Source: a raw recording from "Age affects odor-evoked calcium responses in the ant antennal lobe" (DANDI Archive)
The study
The authors image odour-evoked calcium signals in the antennal lobe of living clonal raider ants (Ooceraea biroi) and ask whether odour coding differs between young, nurse-like workers (about two weeks old) and older, forager-like workers (about two months old). Ants received five general odorants, two alarm pheromones or paraffin oil solvent; odours were at 3% or 48%.

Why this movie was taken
It is one recording of that collection, not chosen for what it shows. An 18-day-old worker was given 48% isopropanol, a general odorant, triggered from 2.4 to 7.4 s. GCaMP6s (brighter when calcium rises) is in Orco-positive olfactory sensory axons in the glomeruli. Right antennal lobe, two-photon; up is lateral, right anterior, though the picture may be rotated or mirrored. Top row: mean of 4 planes 25-70 µm deep; bottom: 4 planes 85-130 µm deep, with separate contrast. Left: fluorescence; right: dF/F against the first 3 volumes (dark grey no change, brighter a rise, black a fall). 40 volumes, 1.21 s apart, 0-47.18 s; 0.385 µm per pixel. Only 8 of 33 planes are used, so some glomeruli are missed. Planes are aligned in x and y only; depth shifts can cause flicker or mottling, and bleaching slow dimming.

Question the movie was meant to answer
Does calcium in the glomeruli change around the isopropanol stimulus, and if so where, when and for how long?

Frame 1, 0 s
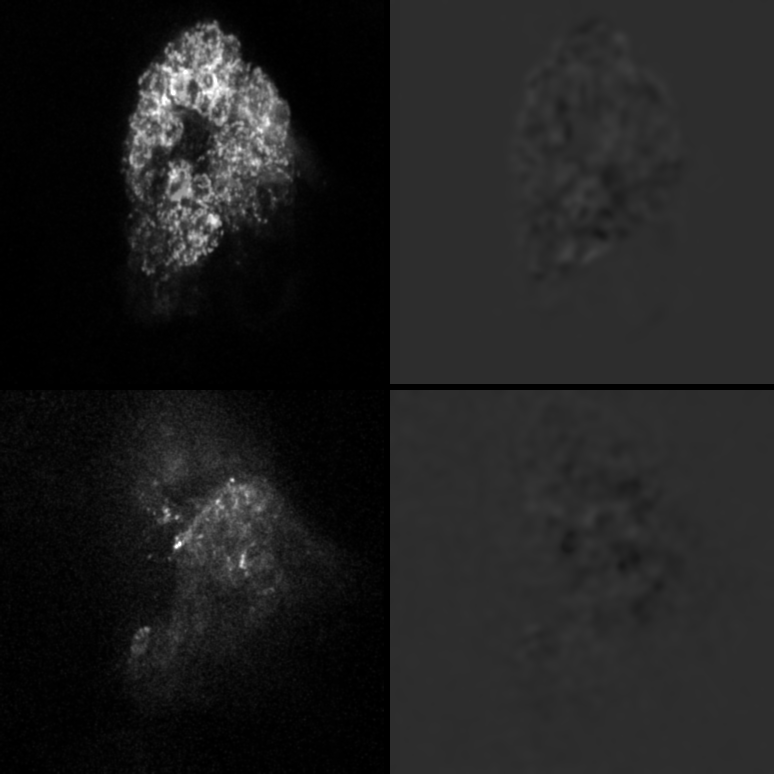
The antennal lobe is at rest, about 2.4 s before the isopropanol trigger. Olfactory sensory neurons in the antenna send their axons here. In insects generally, axons of neurons expressing the same odorant receptor, which works with the co-receptor Orco, converge on one glomerulus, where they synapse onto projection neurons and local interneurons. Clonal raider ants have about 500 glomeruli, so an odour can be encoded by which of them become active. When receptors open, the neurons fire and calcium enters their axon terminals, so GCaMP6s here reports sensory input rather than the output of the lobe.

Resting fluorescence already outlines the anatomy. In the shallower planes, many glomeruli pack around a dark core that lacks labelled terminals, several with bright rims, suggesting that axons are concentrated at their edges. Deeper, a dimmer glomerular cluster is bordered by bright spots and strands, probably incoming axon bundles, and a small glomerulus stands apart.

dF/F is nearly flat at both depths, with weak mottling that follows no glomerular outline. No glomerulus stands out, although this volume is part of its own baseline, so steady spontaneous firing would be invisible. The test is whether isopropanol recruits many glomeruli or a few, and how long their calcium stays raised.

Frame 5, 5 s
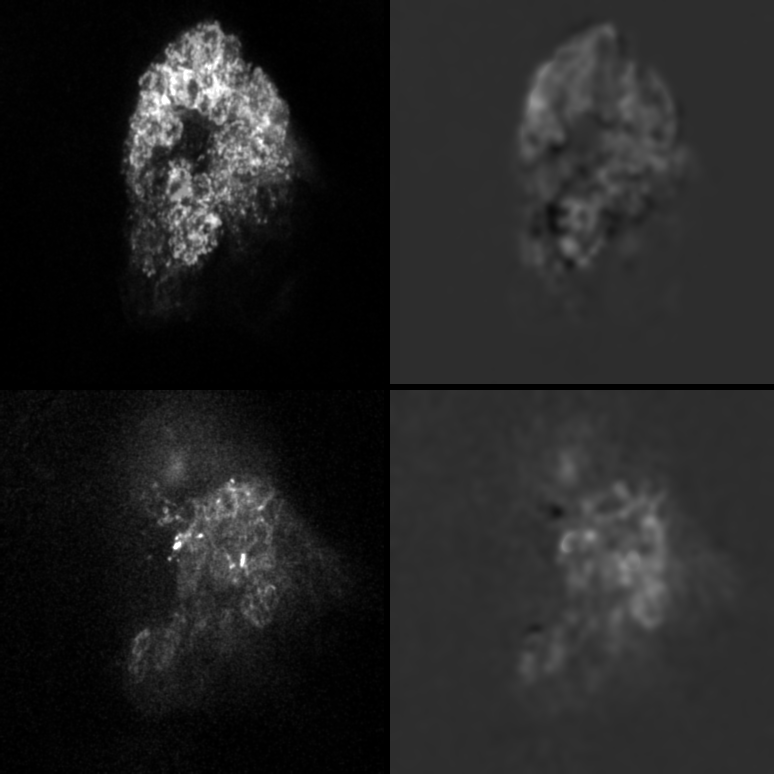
Calcium is starting to rise in the sensory axon terminals about 2.4 s after the isopropanol trigger, because receptors on the antenna are now probably opening and driving the neurons. After a nearly flat start, a few deep patches brighten in dF/F about 1.2 s after the trigger. One volume later the increase covers most of the deep cluster, averaging nearly 30%, and shallow glomeruli join it by about 14%, most clearly along the posterolateral margin. Odour travel, receptor binding and the slow GCaMP6s rise could together account for the lag.

The timing points to the odour: another isopropanol trial from this ant and recordings from two other ants rise in the same volume, whereas the alarm pheromone 4-methyl-3-heptanol at 48% gave this ant no comparable rise. Some depth shift is superimposed, since a ring-shaped glomerulus sharpens at the edge of the cluster and the small isolated glomerulus looks longer. But bright strands and spots that serve as landmarks stay in place while the terminals around them brighten, so movement does not explain the broad gain.

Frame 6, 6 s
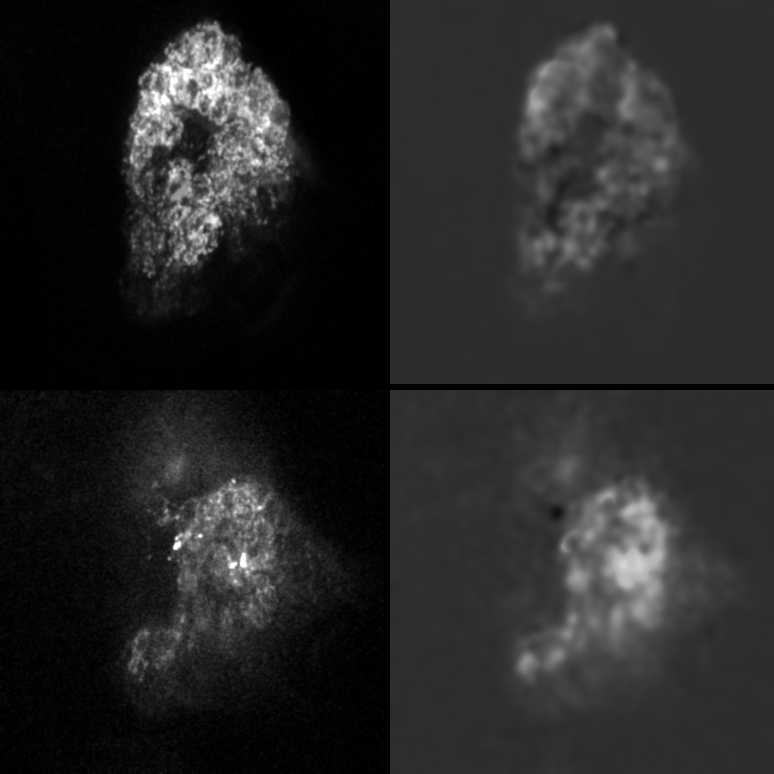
The deep sensory terminals are loading with calcium across nearly the whole cluster about 3.6 s after the trigger, with the odour still on, so this concentrated odour is recruiting many receptor channels at once. Mean deep dF/F climbs from nearly 30% to about 55% within one volume and is strongest in a central patch, whereas the shallow glomeruli gain only about 19%, mainly along the posterolateral margin and in the medial group. The deep neuropil starts dim, so a given calcium influx makes a larger fractional change there; the responding axons may also simply be concentrated at this depth.

Many more deep glomeruli have become distinguishable, which is expected when terminals brighten against dim neuropil. The central strands are already present at 0 s and hold their position, although the second of the pair is now brighter. The ring-shaped glomerulus at the edge and the isolated glomerulus change outline, so small depth shifts still add local errors. The same ant's second isopropanol trial lights up almost the same deep territory, which favours a sensory response over displacement.

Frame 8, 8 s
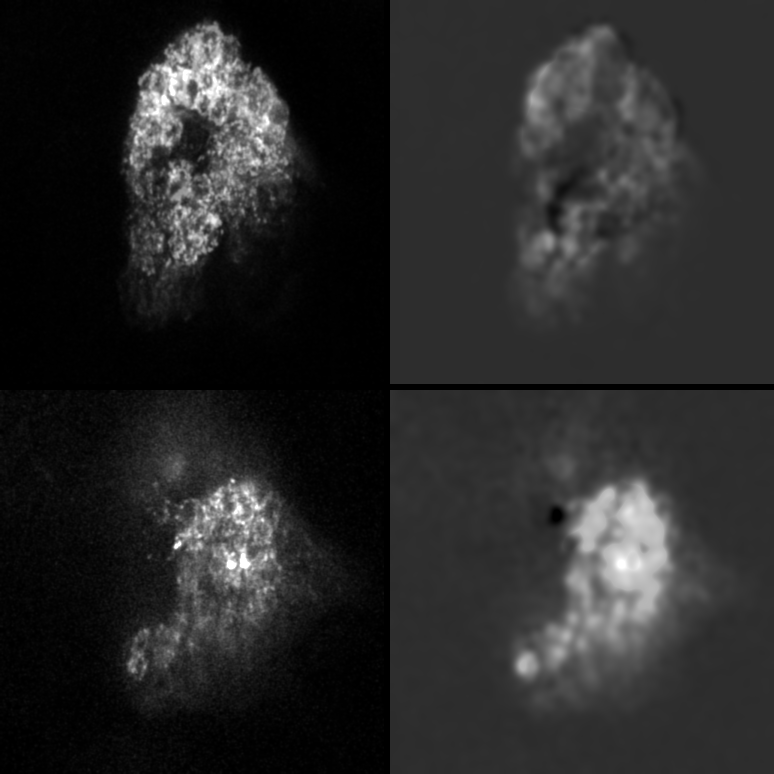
The deep sensory terminals reach a plateau of raised calcium about 1.1 s after the isopropanol trigger closed. Mean deep dF/F has nearly doubled, gaining steeply to 7 s and only a little more by 8 s, which suggests that the drive from the antenna is levelling off while GCaMP6s approaches a steady level. The central patch leads and the rest of the cluster fills in. Odour remaining in the air or on the antenna, together with slow indicator decay, can keep the signal high just after the trigger.

The shallow terminals have already levelled off near a 20% rise, so their response is much weaker in proportion. At 7 s the shallow map becomes sharply mottled and by 8 s it smooths again, which fits a brief shift in depth; the deep signal rises straight through it. Dark spots beside the cluster and next to the core mark where small displacements move structures out of these planes. Movement therefore distorts edges, but the broad deep rise is best read as calcium entry.

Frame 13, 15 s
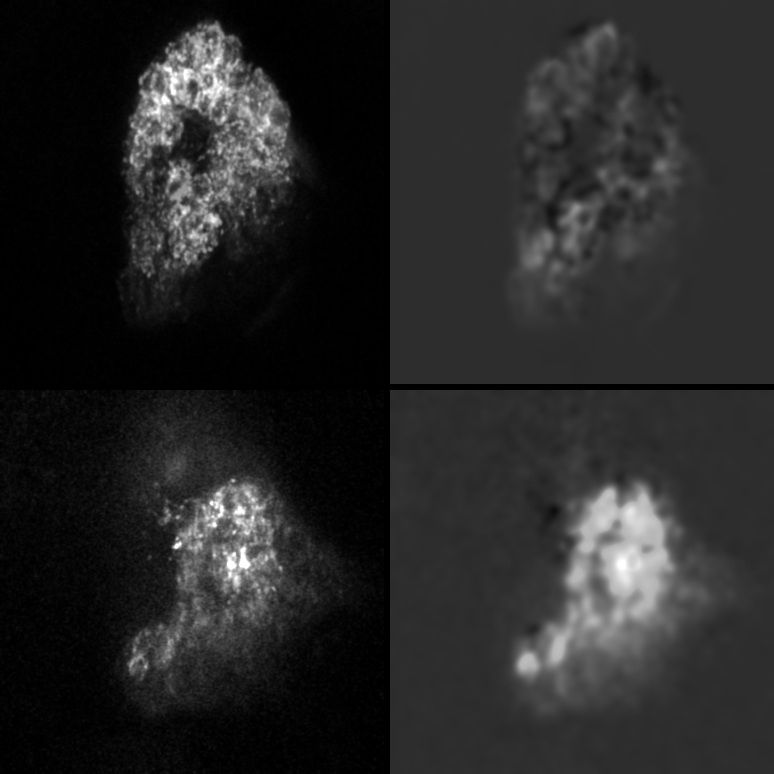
The shallow sensory terminals are losing their calcium signal after odour offset, while the deep terminals stay strongly raised about 7 s after the trigger closed. Shallow dF/F falls from about 18% to 7% between 8 and 15 s, unevenly along the posterolateral margin, with the main glomerular outlines still recognizable; bleaching adds something to this decline. Medial shallow glomeruli remain partly raised. Fine light and dark pairs sharpen most strongly at 13 s, so a small shift is superimposed there.

Mean deep dF/F holds near 95% until 13 s and has only begun to fall by 15 s, with the central patch still strongest. GCaMP6s sheds calcium at roughly 1-5 per second in vitro at 20 °C [PMC5138832], so the indicator alone is unlikely to hold such a plateau. Lingering odour, prolonged receptor activation or slow calcium removal could sustain it. A second isopropanol trial from this ant also keeps its deep signal high long after offset. The dark spot beside the cluster fades by 11 s, and the neighbour of the medial ring-shaped glomerulus brightens further at 13-15 s.

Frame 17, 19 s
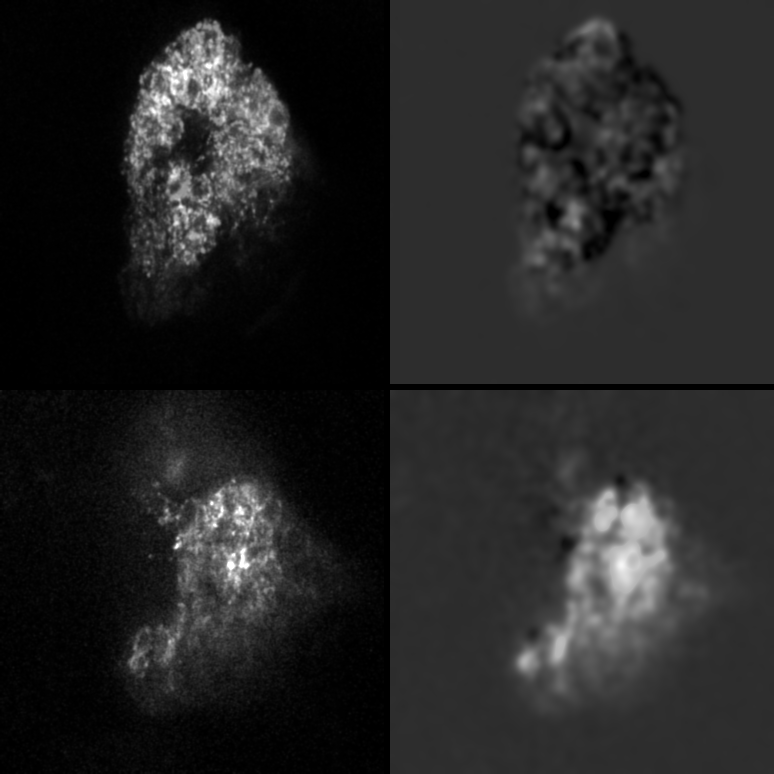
The deep sensory terminals begin to lose calcium 10-12 s after the trigger closed, with mean dF/F down from about 90% at 15 s to about 70%. The cluster breaks into patches as the weaker terminals fade first, while the central one persists. This slow, graded decline fits a fading response whose drive or calcium clearance differs between glomeruli.

The shallow terminals are now back at their starting brightness on average, so their response has ended or is too small to separate from bleaching. Between 17 and 19 s dark crescents sharpen along glomerular rims behind the core and along the anterior edge of the medial group, beside patches that stay bright. Calcium clearance should return terminals toward baseline, not carve falls below it along edges, so a small tissue shift best explains this pattern. The medial ring-shaped glomerulus also opens into a broader ring, again suggesting slight movement in depth. The shift complicates single glomeruli, but it does not account for the persistence of the deep signal over the whole cluster.

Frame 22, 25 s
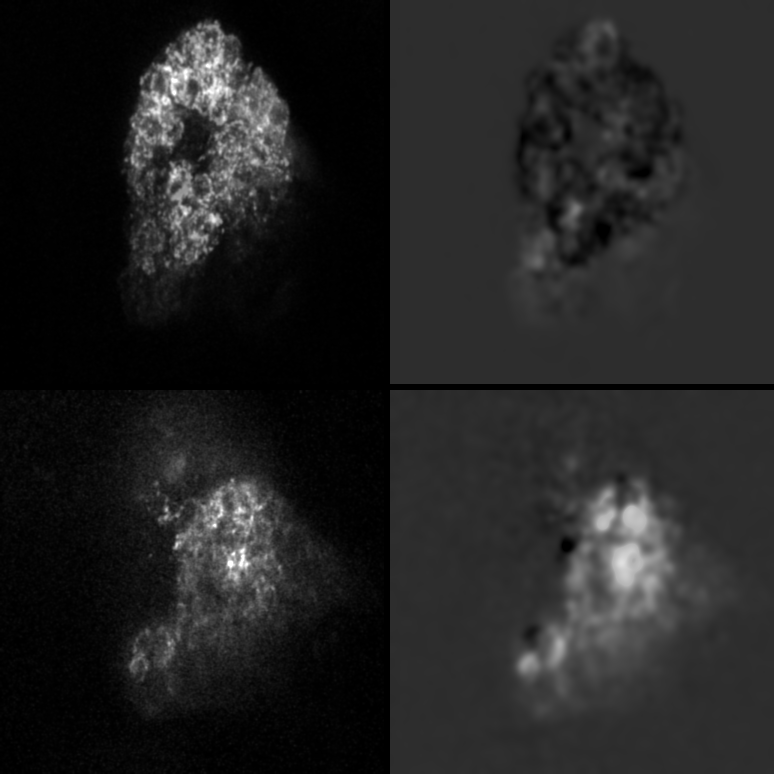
The deep sensory terminals are slowly losing their raised calcium 12-18 s after the trigger closed, and the loss is uneven. Mean dF/F falls from about 70% to 50%, roughly half its peak. The diffuse signal between glomeruli thins, leaving a central patch and two rounded lateral ones. The lateral patches keep their places and have roughly the size and shape of single glomeruli, so they are good candidates for strongly driven isopropanol-responsive units. Why they last is not shown; stronger receptor activation or slower calcium removal is possible. The dark spot deepening on the cluster's posterior edge marks some residual displacement.

The shallow lobe shifts back and forth: strong light and dark mottling at 23 s gives way at 24 s to a smoother, broadly below-baseline map, and partly returns at 25 s. Such a flip within one volume is best explained by tissue movement. Deep dF/F barely steps with it, falling only by about 3 percentage points, so the deep decay follows its own slow course. The broad shallow fall fits bleaching; reduced resting firing is possible.

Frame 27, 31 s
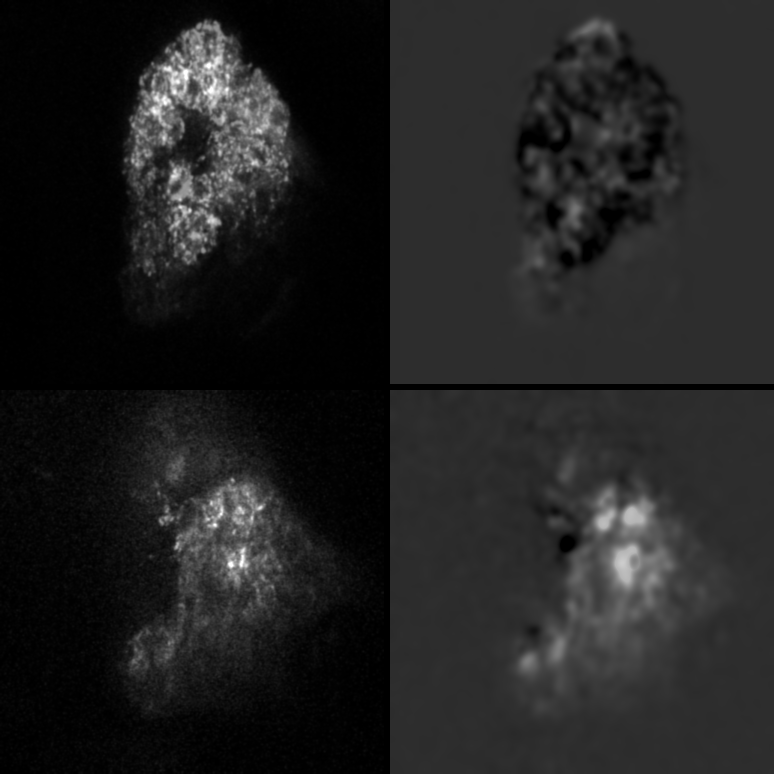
Deep terminal calcium keeps decaying slowly 18-24 s after the trigger closed, from about 50% to 35% above baseline. The diffuse dF/F thins further and the medial ring-shaped pair fades, while the central patch and two lateral ones dim less. The lateral patches coincide with two glomeruli whose ring outlines are now easier to see as the surrounding neuropil dims, which supports them as persistently responding units. The decline far outlasts the decay of GCaMP6s itself, so lingering odour, continued firing or slow calcium removal probably contributes; this movie cannot tell them apart.

A small pit appears within the central patch at a strand that was already bright at 0 s. Its high starting fluorescence, or a slight shift of the strand, would lower dF/F there without meaning that these axons are inhibited.

The shallow terminals do not brighten again. Their mottling eases slightly at 28 s, then the dark crescent behind the core and the anterior edge of the medial group deepen from 29 s, as small tissue shifts continue on top of bleaching.

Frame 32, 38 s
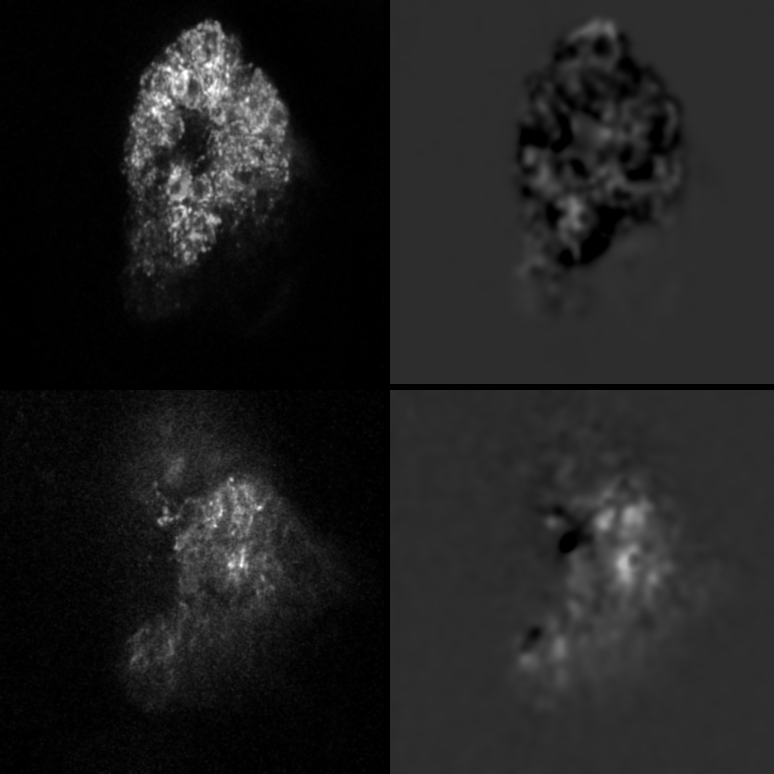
The deep sensory terminals lose more of their raised calcium 24-30 s after the trigger closed. Mean dF/F holds near 30-35% through about 34 s, then drops to about 18% by 38 s: the two lateral patches dim and the central one narrows around its pit. As the lateral terminals dim, the ring outlines of their glomeruli lose contrast against the strands, and the medial pair becomes one faint, broad outline. These glomeruli stay in the same places, so decay of a long response is the simplest account of the general fall, with small changes in depth altering some outlines. Two recordings from other ants also return toward baseline over tens of seconds after the same odour.

Falls below baseline deepen behind the cluster and beside the medial pair, which shows that registration is still imperfect, and bleaching may contribute.

The shallow lobe keeps its mottled mismatch. A small ring-shaped glomerulus becomes clearer at the medial end of the core, while the anterior edge of the medial group stays well below baseline. This edge-bound pattern gives no sign of a renewed odour response.

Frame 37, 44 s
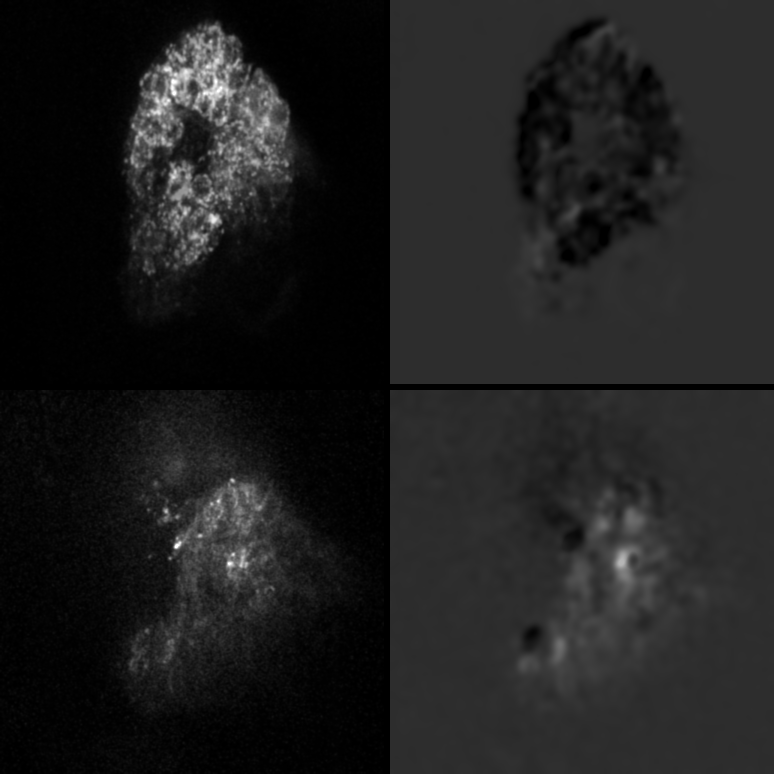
Deep terminal calcium is near the end of its slow decline 31-36 s after the trigger closed, and no new sensory response appears. Mean dF/F falls from about 18% to 11% by 40 s, holds there through 42 s and is about 8% by 44 s, with the lateral patches weakening further. The central patch persists around its pit.

The shallow terminals flip between two states: the strong mottling of 38 s gives way within one volume to a smoother, broadly below-baseline map, partly returns at 41-42 s, and smooths again by 44 s. Slow GCaMP6s could hardly reverse this way across so many glomeruli, so the brain is probably moving between nearby positions. During the largest flip, just after 38 s, mean deep dF/F changes by only about 2 percentage points, showing that such movement alone need not produce a large deep signal. Bright spots on the cluster's posterior edge sharpen by 44 s and the dark spot there fades, consistent with a partial return in depth. The lasting shallow fall fits bleaching plus residual mismatch; reduced resting firing cannot be excluded.

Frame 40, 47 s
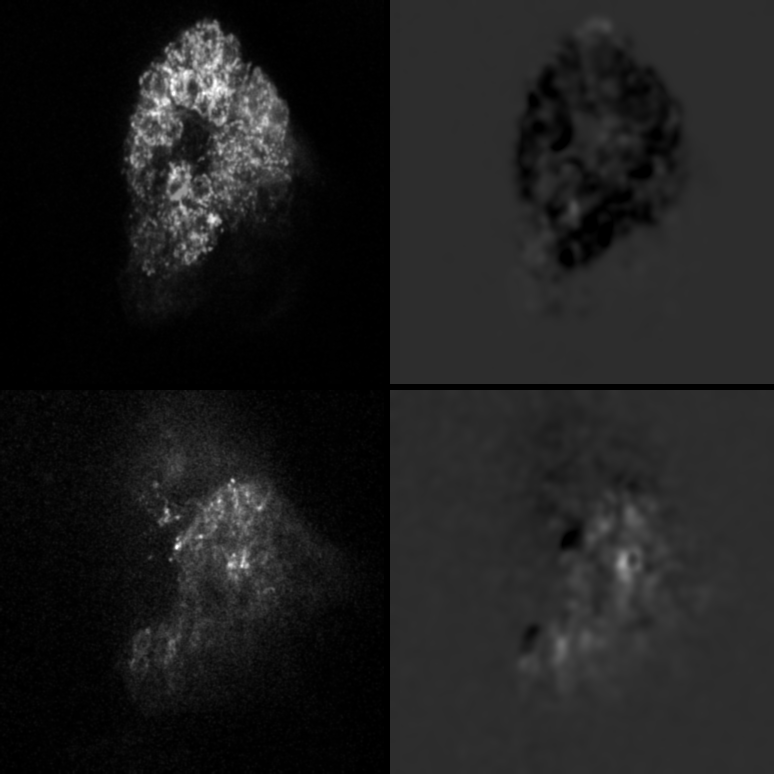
The sensory terminals end the recording almost back at resting calcium on average, about 37-40 s after the trigger closed, and show no new response. Mean deep dF/F is only about 4% above its starting level, with a local remnant around the central pit. Bleaching lowers the apparent baseline, so some calcium may still be raised, but residual displacement of the bright strands could also leave this remnant. The deep lateral patches sharpen briefly at 46 s and are weaker by 47 s.

The shallow terminals change little until 46 s, when the dark crescent behind the core and the below-baseline anterior edge of the medial group sharpen again. The lateral tip flips from below baseline to slightly above it, and the dark spot behind the deep cluster deepens, so small shifts continue to the end. The shallow mean is about 13% below its start, mostly consistent with bleaching.

Overall, isopropanol evoked a strong, slowly decaying rise across many deep glomeruli and a weaker, shorter one in the shallow lobe, with movement blurring the identity and exact duration of single glomerular responses.

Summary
Olfactory sensory neurons in the antenna send axons to glomeruli of the antennal lobe. In insects generally, each glomerulus collects axons sharing one receptor, so an odour is encoded by which glomeruli are active. GCaMP6s here reports calcium in those axons, the lobe's input.

At 0 s the terminals are at rest, with flat dF/F. From about 4-5 s, during isopropanol, calcium rises across the deep cluster and more modestly in shallow glomeruli. By 8 s mean deep fluorescence has nearly doubled, while the shallow rise levels off near 20%. The shallow signal is back to its starting level by about 17-19 s. The deep plateau lasts to about 13 s, falls to half its peak by about 25 s and is nearly gone on average at 47 s, apart from a central remnant. Small depth shifts mottle the shallow map repeatedly and alter some outlines, and bleaching lowers the late signal.

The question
Yes: calcium in the glomeruli probably rises in response to isopropanol. The rise begins 1-2 s after the trigger, covers most of the deep cluster and, weakly, many shallow glomeruli, mainly along the posterolateral margin and in the medial group. It peaks between odour offset and about 6 s later in the deep planes. The shallow response lasts roughly 10 s and the deep one more than 30 s. Movement alone is a poor explanation: landmarks stay in place as terminals brighten, and large late flips of the shallow map barely change deep brightness. Another isopropanol trial from the same ant shows nearly the same deep map, and recordings from two other ants rise in the same volume. The same ant's trial with the alarm pheromone 4-methyl-3-heptanol at 48% shows no comparable rise. Individual responding glomeruli and exact durations remain uncertain because depth shifts and bleaching distort single regions, and no solvent trial was compared.

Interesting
First, the deep response far outlasts the 5 s stimulus. GCaMP6s decay alone should be much faster (about 1-5 per second in vitro at 20 °C [PMC5138832]), so isopropanol may linger on the antenna, keep the neurons firing or leave slowly cleared calcium. Confidence is high for the long signal, low for its cause. Measuring odour at the antenna while recording receptor-neuron spikes would separate these.

Second, the fractional response is several times larger in deep than in shallow planes. Isopropanol-sensitive axons may concentrate there, but the deep planes also start dim, which enlarges dF/F. Confidence is high for the difference, moderate at most for a real spatial code. Full-stack imaging registered in depth, with a calcium-insensitive red marker and several concentrations, would test it.

Third, several shallow glomeruli have bright rims at 0 and 47 s. Sensory terminals may concentrate in an outer shell, as in honeybee glomeruli, leaving the centre to other neurites. Confidence is moderate, because averaging planes blurs structure. Co-labelling sensory axons and projection neurons, or electron microscopy, would test it.

